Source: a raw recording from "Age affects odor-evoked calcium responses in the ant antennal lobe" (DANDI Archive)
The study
The authors image odour-evoked calcium in the antennal lobe of living clonal raider ants (Ooceraea biroi), asking whether odour coding differs between young, nurse-like ants (about two weeks) and older, forager-like ants (about two months). Ants receive five general odorants, two alarm pheromones (at 3% or 48%) or paraffin oil solvent.

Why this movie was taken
It is one trial of many in that collection, not chosen for what it shows and possibly uneventful. A 15-day-old clonal line B worker (ie1-DsRed, ObirOrco-QF2, 15xQUAS-GCaMP6s) gets 3% ethylpyrazine, a general odorant, triggered from 2.4 to 7.4 s. GCaMP6s reports calcium in Orco-positive olfactory sensory axons in the glomeruli. Two-photon, right antennal lobe; up is lateral, right anterior, though the picture may be rotated or mirrored. Top: mean of 4 planes 25-70 µm deep; bottom: 85-130 µm. Left: fluorescence, contrast set separately per row. Right: dF/F against the first 3 volumes, dark grey no change, brighter a rise, black a fall. 40 volumes, 1.21 s apart, 0-47.18 s; 0.385 µm pixels. Only 8 of 33 planes are used, so some glomeruli are missed. Alignment is in x and y only: depth shifts can give flicker or bright and dark mottling, and bleaching slow dimming.

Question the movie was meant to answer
Does calcium change in the antennal lobe around the odour, and if so where, when and for how long?

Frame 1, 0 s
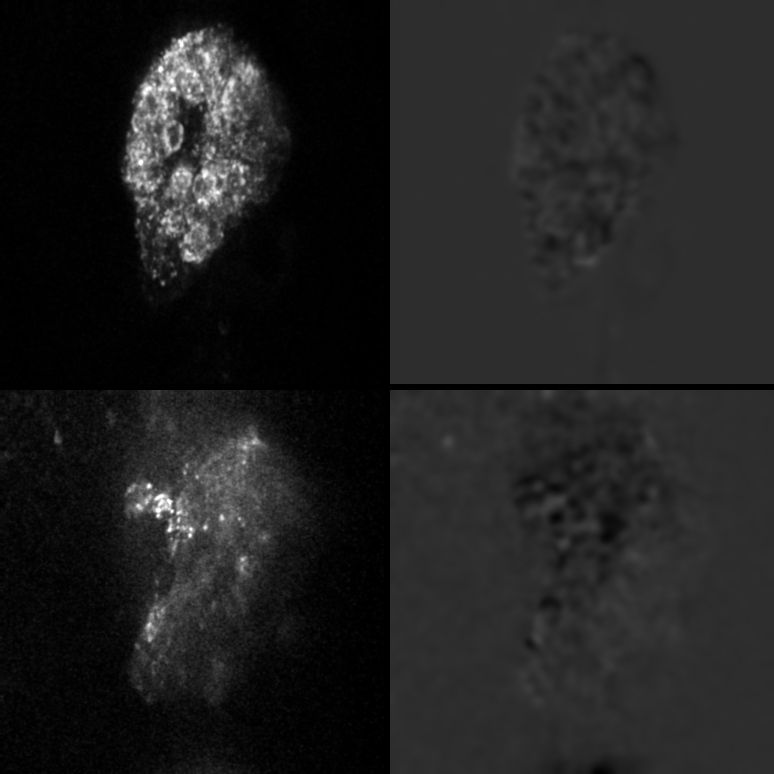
The right antennal lobe of a young clonal raider ant is at rest, awaiting odour. Olfactory sensory neurons in the antenna send axons here, and, as known from other insects, those expressing the same receptor generally converge on one glomerulus, where they synapse onto projection neurons and local interneurons. Because GCaMP6s is driven by Orco, the signal comes from the sensory axons: the input to the lobe, not its output. Odour binding to receptor-Orco channels should depolarise some of these neurons, and calcium entering their terminals would brighten particular glomeruli. Ethylpyrazine will test which ones, and for how long.

In the shallower slab, labelled terminals pack into rounded glomeruli, some brighter at their rims, around a dark core that probably holds unlabelled neurites. The deeper slab has sparser labelling: a cluster of bright puncta and faint streaks that are probably axon bundles, dimmed partly by light scatter in tissue.

Resting fluorescence mostly shows where the axons lie and their basal calcium, so a bright glomerulus is not necessarily active. The dF/F is finely mottled and slightly dark, with no whole glomerulus rising. This volume belongs to its own baseline, so the mottling more likely reflects small tissue shifts than calcium signalling.

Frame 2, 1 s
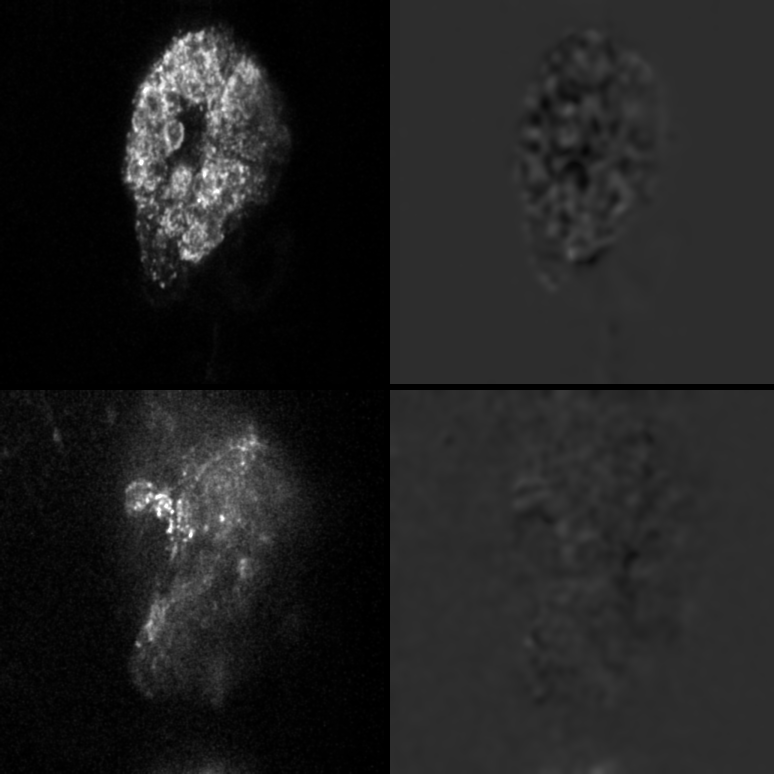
The sensory axons are still in their resting state, with the odour trigger about a second away, and no glomerulus has shown a calcium rise. The mottling has grown coarser in the shallower slab and faded in the deeper one. At the edge of the deeper puncta cluster, light and dark bands lie side by side. A calcium rise would be expected to fill the terminals of a glomerulus, whereas paired bands are what a structure leaves when it shifts slightly against its own baseline.

The anatomy agrees: the rounded glomerulus beside those puncta and the thin axon streak along the lobe's margin are now sharper, as if the brain had moved slightly in depth, probably through muscle, gut or haemolymph movements in the living ant. The weaker deep mottling supports the earlier reading that it was motion. Spontaneous firing in single axons can't be excluded, but an odour response will have to fill a glomerulus and last beyond this flicker.

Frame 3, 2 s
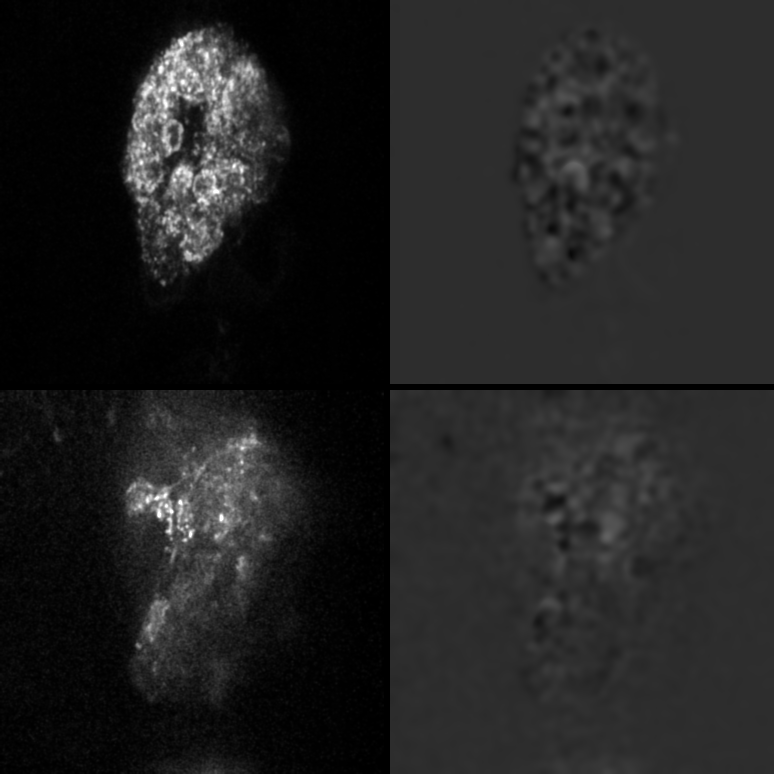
The sensory axons still show no odour response, although the valve is triggered at about the time of this volume. Ethylpyrazine must still travel to the antenna, enter the sensilla and open receptor-Orco channels before calcium can rise in the terminals, so silence is expected here.

The most tempting candidate is a glomerulus bordering the dark core, whose core-facing rim is now a bright arc. That same edge was dark a volume earlier, and the rise follows the rim without filling the glomerulus. Its neighbour also shows a crisper ring of labelled terminals, so a slightly different depth of each glomerulus is probably being sampled. In the deeper slab the bright puncta dim while a patch beside them brightens, again a mixed pattern that favours movement.

This volume is the last of the three in the baseline, so the opposite swings partly reflect comparison with their own average. A real response should now stand out from it.

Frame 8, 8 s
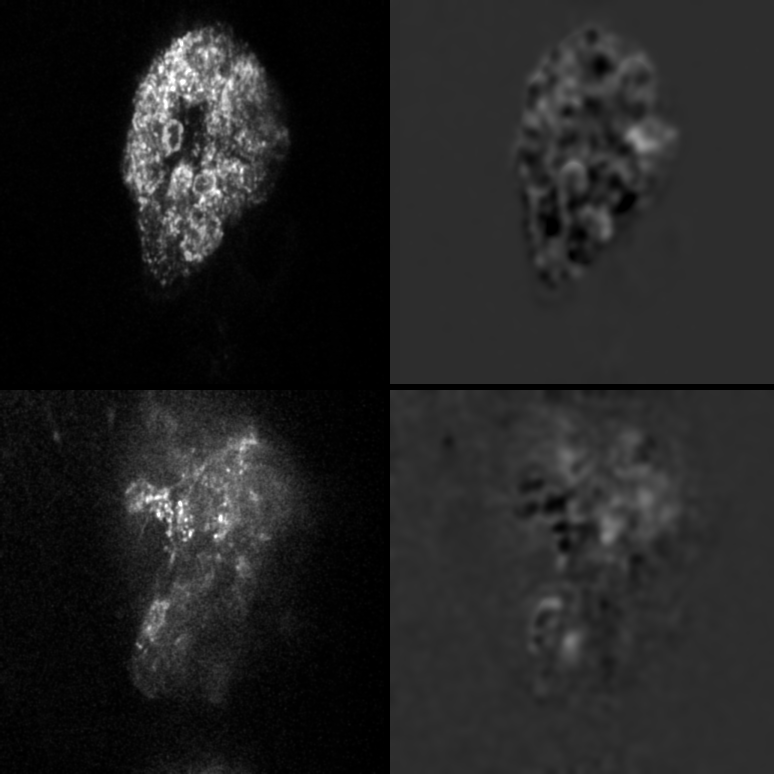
Ethylpyrazine has very probably begun to activate a small subset of sensory axons. In the shallower slab, terminals at the lobe's anterior margin (if the stated orientation holds) first brighten at about 5 s, some 2.4 s after the trigger, then climb in each volume to roughly 55% above rest at 8 s, about a second after the trigger ended. Unlike the earlier flicker, this rise fills a compact patch about 13 µm across, roughly one glomerulus, without a matching dark band. In a second ethylpyrazine trial of this ant the same place also rises from about 5 s; in an ethanol trial it doesn't. The gradual climb probably combines odour arrival, sustained firing and slow GCaMP6s kinetics.

In the deeper slab, terminals beside the posterior glomerulus join from about 6 s, reaching roughly 40% above rest, a second likely response. The broader anterior glow there is less clear, because its brightest puncta were already rising at about 2 s, as the trigger opened.

The deepening dark spots and glomerular rims elsewhere fit depth drift better than inhibition: nearly the same mottling appears with ethanol at 2-5 s. Most other glomeruli in these planes show no convincing rise, so the visible response looks sparse.

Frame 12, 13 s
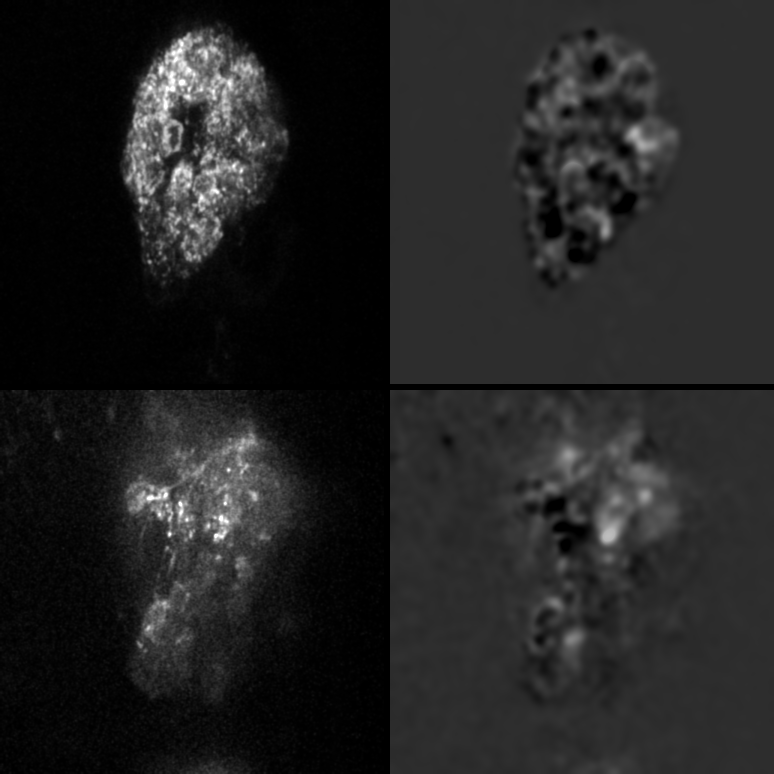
The responding sensory axons at the anterior margin are still elevated almost 6 s after the trigger ended. In the shallower slab their patch levelled off at about 10 s, roughly two-thirds above rest, and keeps the same place and strength, so calcium entry has probably outlasted the stimulus. GCaMP6s usually decays within a few seconds, so slow indicator kinetics alone are a poor explanation; lingering ethylpyrazine or prolonged firing could sustain it. In Drosophila, calcium in receptor-neuron axons can also outlast an odour pulse (PMC5960692).

Drift continues beside this. The crisp ring of terminals in one shallower glomerulus has blurred, and dark spots have deepened across that slab. In the deeper slab the compact puncta are still brightening while the neighbouring cluster stays dark, a pairing that tissue moving in depth explains well. The broader anterior glow is harder to dismiss.

The patch beside the posterior glomerulus has strengthened and is now also near a plateau. The arcs outlining that glomerulus began at 2-4 s, as the tissue moved, whereas the patch rose only from about 6 s and has no dark partner, so its terminals are probably responding to the odour too.

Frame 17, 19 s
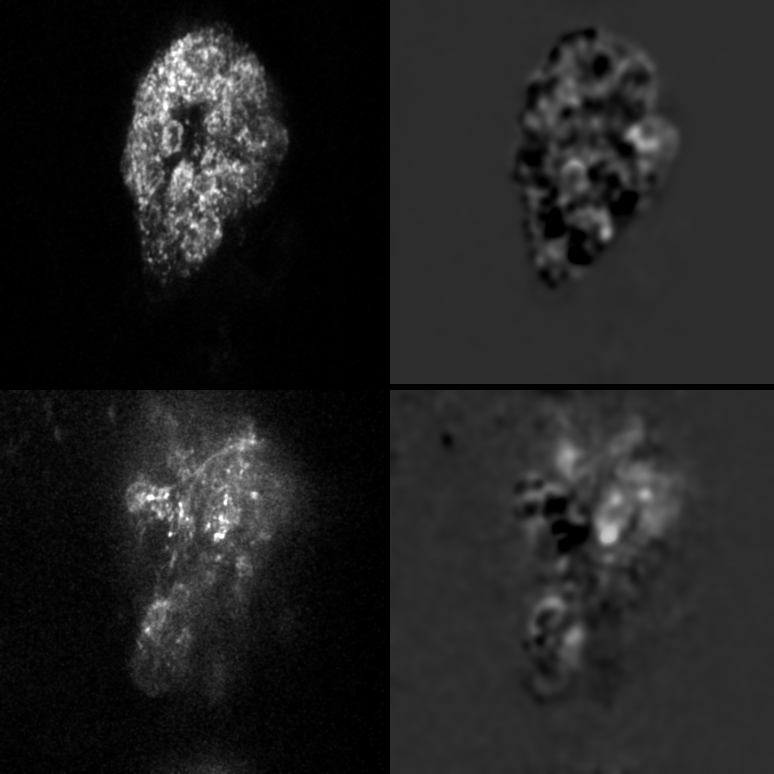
The sensory axons show no recovery almost 12 s after the trigger ended. In the shallower slab the anterior patch holds at about two-thirds above rest, brightest in its inner part with a weaker rim, and the patch beside the posterior glomerulus in the deeper slab is equally steady. Calcium in these terminals has therefore probably stayed high well beyond odour delivery. In the same ant's second ethylpyrazine trial the anterior site is also still raised at this time, although that trial's drift pattern is different, so displacement alone is an unlikely cause here.

Elsewhere, displacement explains more than calcium does. In the deeper slab the compact puncta have stopped climbing but stay bright beside the persistently dark cluster, while the axon streak along the lateral margin and the outline of the posterior glomerulus look crisper, as if the brain had settled at a new depth. The broad anterior glow probably mixes the two. No new glomerulus has joined, so the lobe is holding its early pattern of input.

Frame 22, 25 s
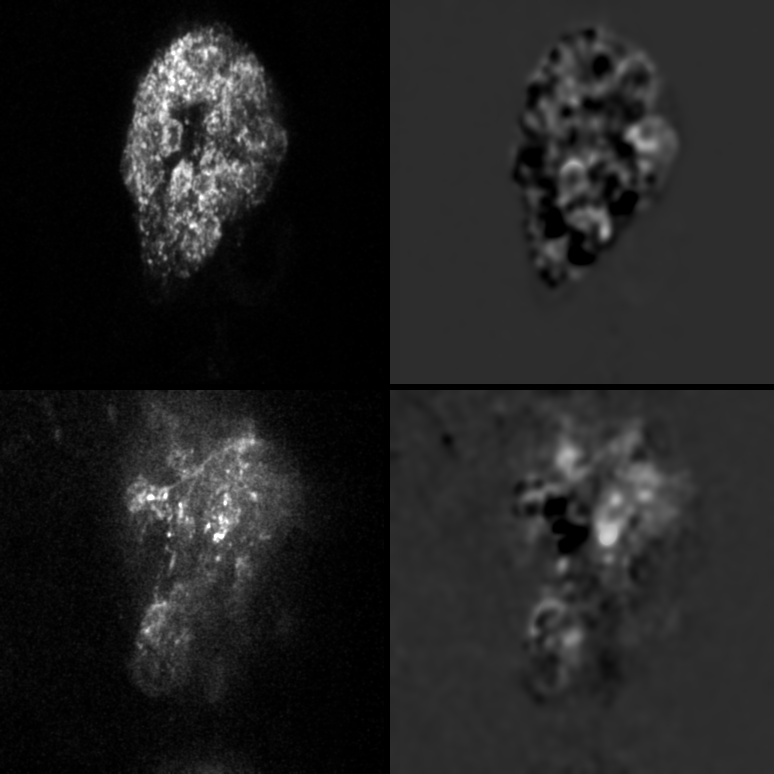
The sensory axons have reached a near-steady state, with neither clear recovery nor recruitment of a new glomerulus almost 18 s after the trigger ended. In the shallower slab, the inner spot of the anterior patch is slightly dimmer, but the rest of the lobe has dimmed by a similar few per cent, so the responding terminals have lost little relative to their neighbours. The patch beside the posterior glomerulus also stays more than 50% above rest.

In the deeper slab, the compact puncta and their dark neighbours hold together, as do the light and dark arcs around the posterior glomerulus. Bright and dark areas locked in this way are what a brain resting at a new depth would leave. The two odour-timed patches lack such dark partners, so their plateau more probably reports lasting calcium: sustained firing, odour lingering at the antenna or slow calcium removal would each produce it, and this signal can't separate them. The anterior glow only wavers from volume to volume.

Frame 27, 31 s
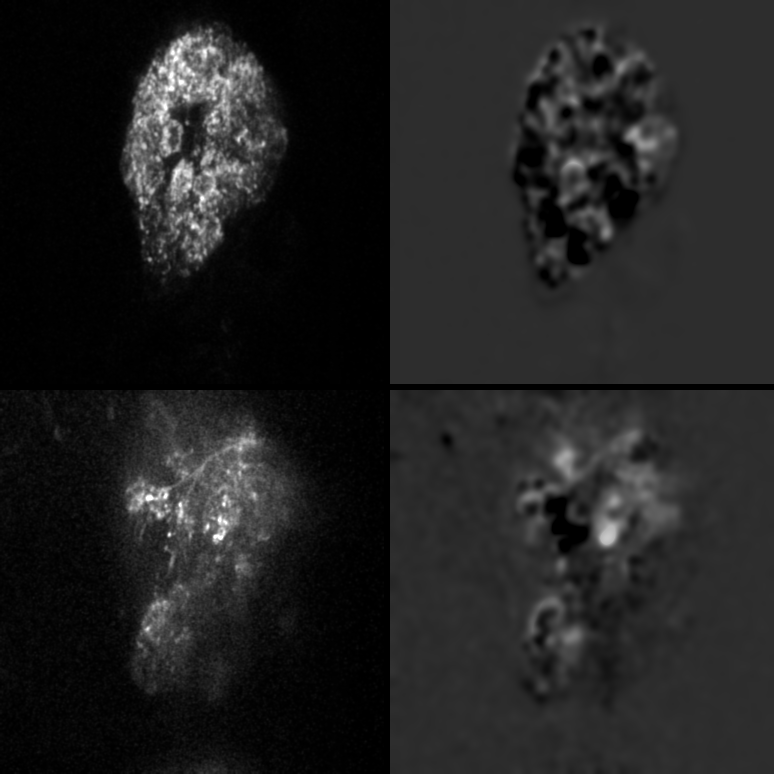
The responding sensory axons are probably starting a slow, partial recovery nearly 24 s after the trigger ended. The anterior patch in the shallower slab has slipped from about 65% above rest at 25 s to about 55%, and the patch beside the posterior glomerulus in the deeper slab from over 50% to a little over 40%. Some of this is general, because the rest of the shallower lobe dims by 2-3% and a bright arc in a medial glomerulus, never a convincing responder, fades too; but the two odour-timed patches lose more than that. Calcium leaving the terminals as firing subsides would fit, at a pace too slow for GCaMP6s kinetics alone.

Other changes look like movement. In the deeper slab, the axon streak along the lateral margin blurs and by 30-31 s sharpens again as a thin line, with a dark spot beside its anterior end. A late burst of firing should also brighten the terminals it supplies, and no glomerulus newly fills. The broad anterior glow is weaker, but its compact puncta stay as bright as before, as expected if depth, not calcium, holds them there.

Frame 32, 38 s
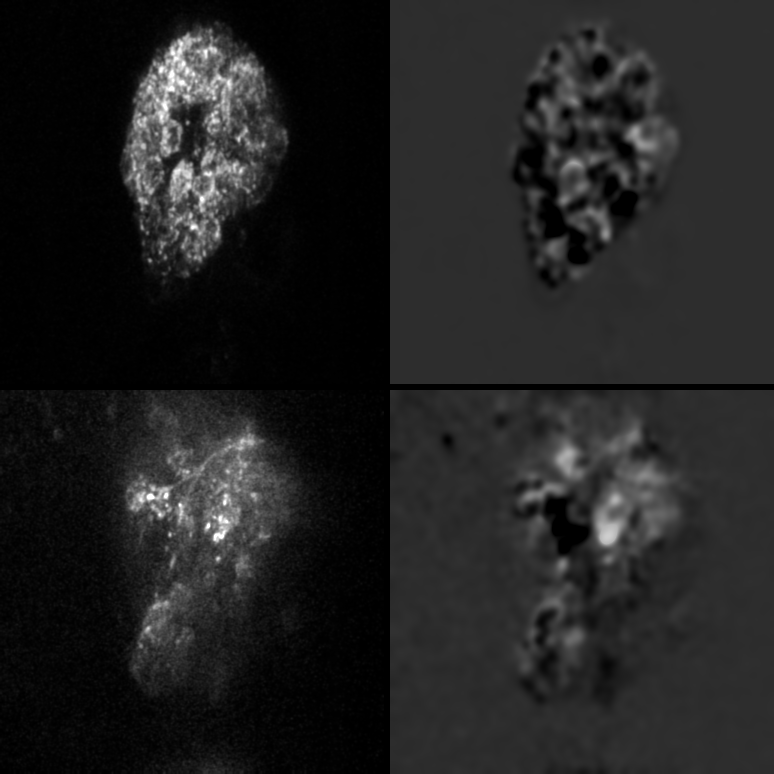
The responding sensory axons still have not returned to rest about 30 s after the trigger ended, but the two patches are no longer moving together. The anterior patch in the shallower slab is holding at about 55% above rest, while the one beside the posterior glomerulus in the deeper slab has eased to below 40%. Terminals of different receptor types can clear calcium, or stop firing, at different rates, and this could be an example, though a small depth shift could also dim the posterior patch. Its jump in the single volume at 35 s, shared with the arc around that glomerulus and gone a volume later, was probably movement.

The axon streak along the lateral margin becomes patchy at 36 s and partly re-forms by 38 s without any glomerulus filling, which again suits structures slipping in and out of the sampled depths. The broad anterior glow in the deeper slab wavers around its 31 s level, and its compact puncta are still bright beside the dark cluster. No new odour pulse is scheduled, and nothing here suggests a second response.

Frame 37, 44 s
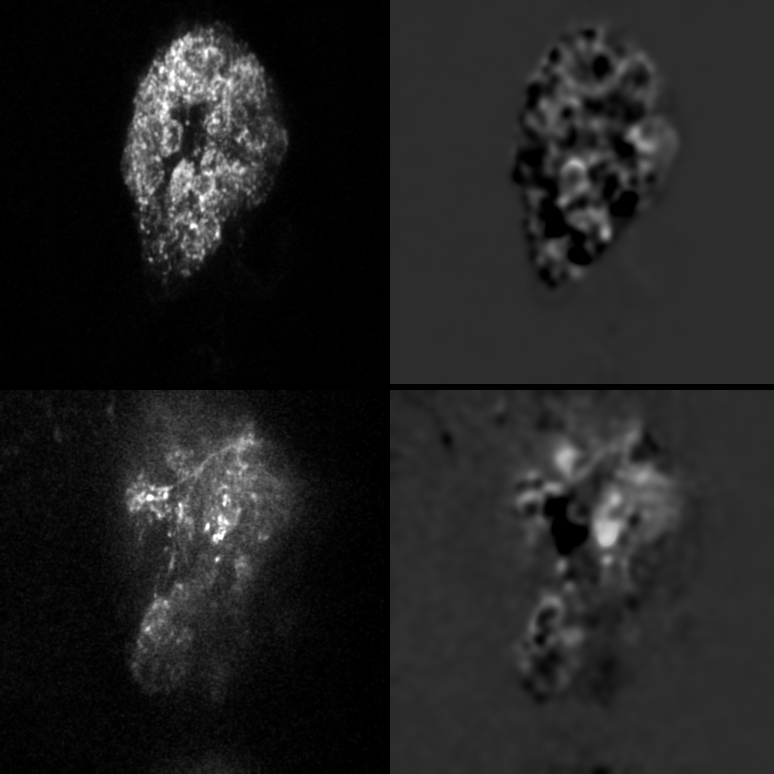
The sensory axons keep part of their response more than 36 s after the trigger ended, with no new glomerulus filling. The anterior patch in the shallower slab remains about 50% above rest, slightly below its level at 38 s, and the patch beside the posterior glomerulus in the deeper slab has sunk to about 30%, little more than half its plateau. Calcium is probably still clearing slowly from these terminals, the posterior ones further along; slow bleaching or drift could account for some of the loss.

In the deeper slab, the compact puncta stay bright beside the dark cluster, as they would if the tissue remained displaced. The axon streak along the lateral margin returns as a thin line at 39-41 s, breaks up at 42 s and is back by 44 s. Axon bundles flickering within a volume or two, without a matching rise in any glomerulus, are more likely being moved through the sampled depths than firing in bursts. In the shallower slab, rims of more medial glomeruli sharpen, which fits the same small movements.

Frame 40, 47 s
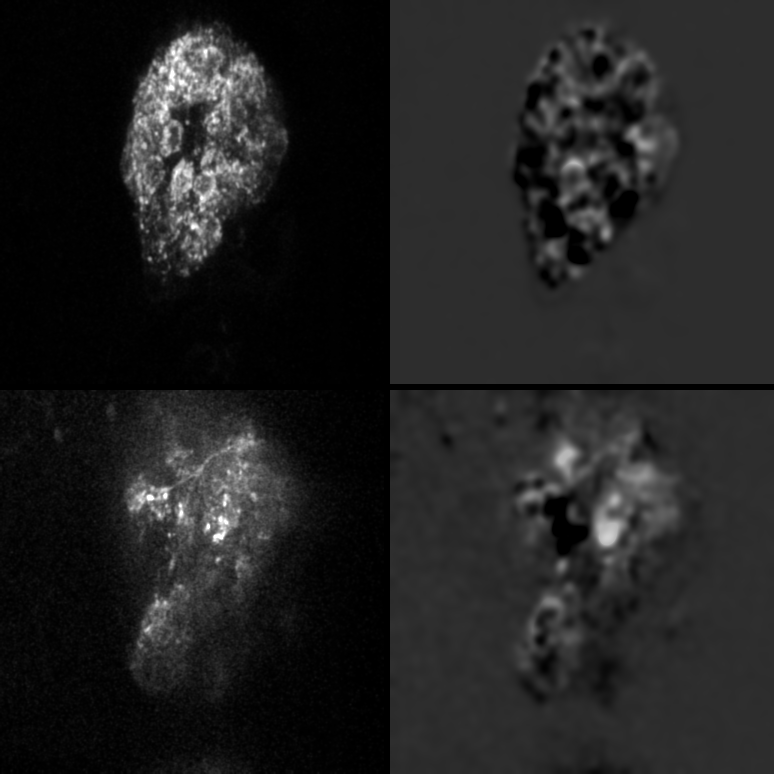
The sensory axons end the recording only partly recovered, almost 40 s after the trigger ended. The anterior patch in the shallower slab is still about 50% above rest, having lost roughly a quarter of its peak, while the patch beside the posterior glomerulus in the deeper slab is down to about 20%, having lost more than half. The compact puncta between them stay bright beside the dark cluster, and the lateral axon streak blurs at 46 s and returns at 47 s, so displaced tissue and declining calcium coexist.

Over the whole trial, ethylpyrazine very probably raised calcium in axon terminals at the anterior margin from about 5 s and, with less certainty, beside the posterior glomerulus from about 6 s. In a second ethylpyrazine trial of this ant the anterior site rises at the same time and falls to about half its peak by 47 s, and the posterior region rises too; in an ethanol trial neither does, although similar drift occurs. Calcium in the terminals therefore outlasted the odour by tens of seconds, but its full duration is not seen, and weak responses could be hidden by mottling or lie in unsampled planes.

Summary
Olfactory sensory axons carry odour input from the antenna into the lobe's glomeruli, where Orco-driven GCaMP6s reports calcium in their terminals. At 0-2 s the axons were at rest, with only fine mottling. Ethylpyrazine was triggered from 2.4 to 7.4 s. From about 5 s, terminals in one glomerulus-sized patch at the anterior margin of the shallower slab brightened, levelling off at about 10 s, roughly two-thirds above rest. From about 6 s, terminals beside the posterior glomerulus in the deeper slab probably joined. Odour arrival, receptor-Orco opening and calcium entry would produce such delayed climbs. Both patches held to about 25 s, then declined slowly; by 47 s the anterior one had lost roughly a quarter of its peak and the posterior one more than half. Meanwhile the brain shifted in depth from about 2 s: glomerular rims and a lateral axon bundle changed focus, and in the deeper slab one group of puncta darkened while another brightened and stayed so.

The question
Largely answered for the strongest site. Calcium very probably rose in sensory terminals at the anterior margin, starting about 5 s, some 2.4 s after the trigger, and was still raised at 47 s. The same site rose from about 5 s in a second ethylpyrazine trial of this ant and fell to about half its peak by 47 s. It didn't rise in an ethanol trial, even while similar mottling was present at 2-5 s, so drift alone is a poor explanation. The patch beside the posterior glomerulus is probable: its region also rose with ethylpyrazine and not with ethanol, but the deeper planes match less well between trials. The deeper anterior glow is mixed, and its brightest puncta look like drift. The full duration is unknown, and bleaching or drift may shape part of the decline. Sparseness is not established: in the second trial, glomeruli throughout the deeper slab rose. Two other young ants given 3% showed no comparably clear, lasting rise.

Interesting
1. Some shallow glomeruli have labelled terminals concentrated in a rim, clearest beside the dark core at 0 and 8 s. Orco-positive axons may occupy the glomerular cortex, as receptor axons do in honeybees (PMC5660842), leaving the centre to other neurites. Moderately sure of the rim, less of its meaning. Test: co-label projection neurons, or use electron microscopy.

2. The depth shift began by the 2.4 s volume, too early for the odour to have caused it, and a closely similar shift began at the same time with ethanol, then reversed. Valve airflow, scanning or the ant's own movements could be responsible, and ethylpyrazine need not be. Moderate confidence. Test: film the body during imaging, compare with trials without a valve opening, and track depth with the co-expressed DsRed, if visible in the lobe.

3. Terminal calcium stayed raised almost 40 s after the trigger ended. In an older ant given 48% ethylpyrazine, one deep glomerulus likewise rose from about 6 s and stayed bright to 47 s, and fly receptor axons can outlast an odour pulse (PMC5960692). Lingering odour, prolonged firing or slow calcium removal could each extend the signal. Moderately sure that it persists, unsure why. Test: a photoionisation detector, antennal recordings, longer trials and full-stack depth alignment.

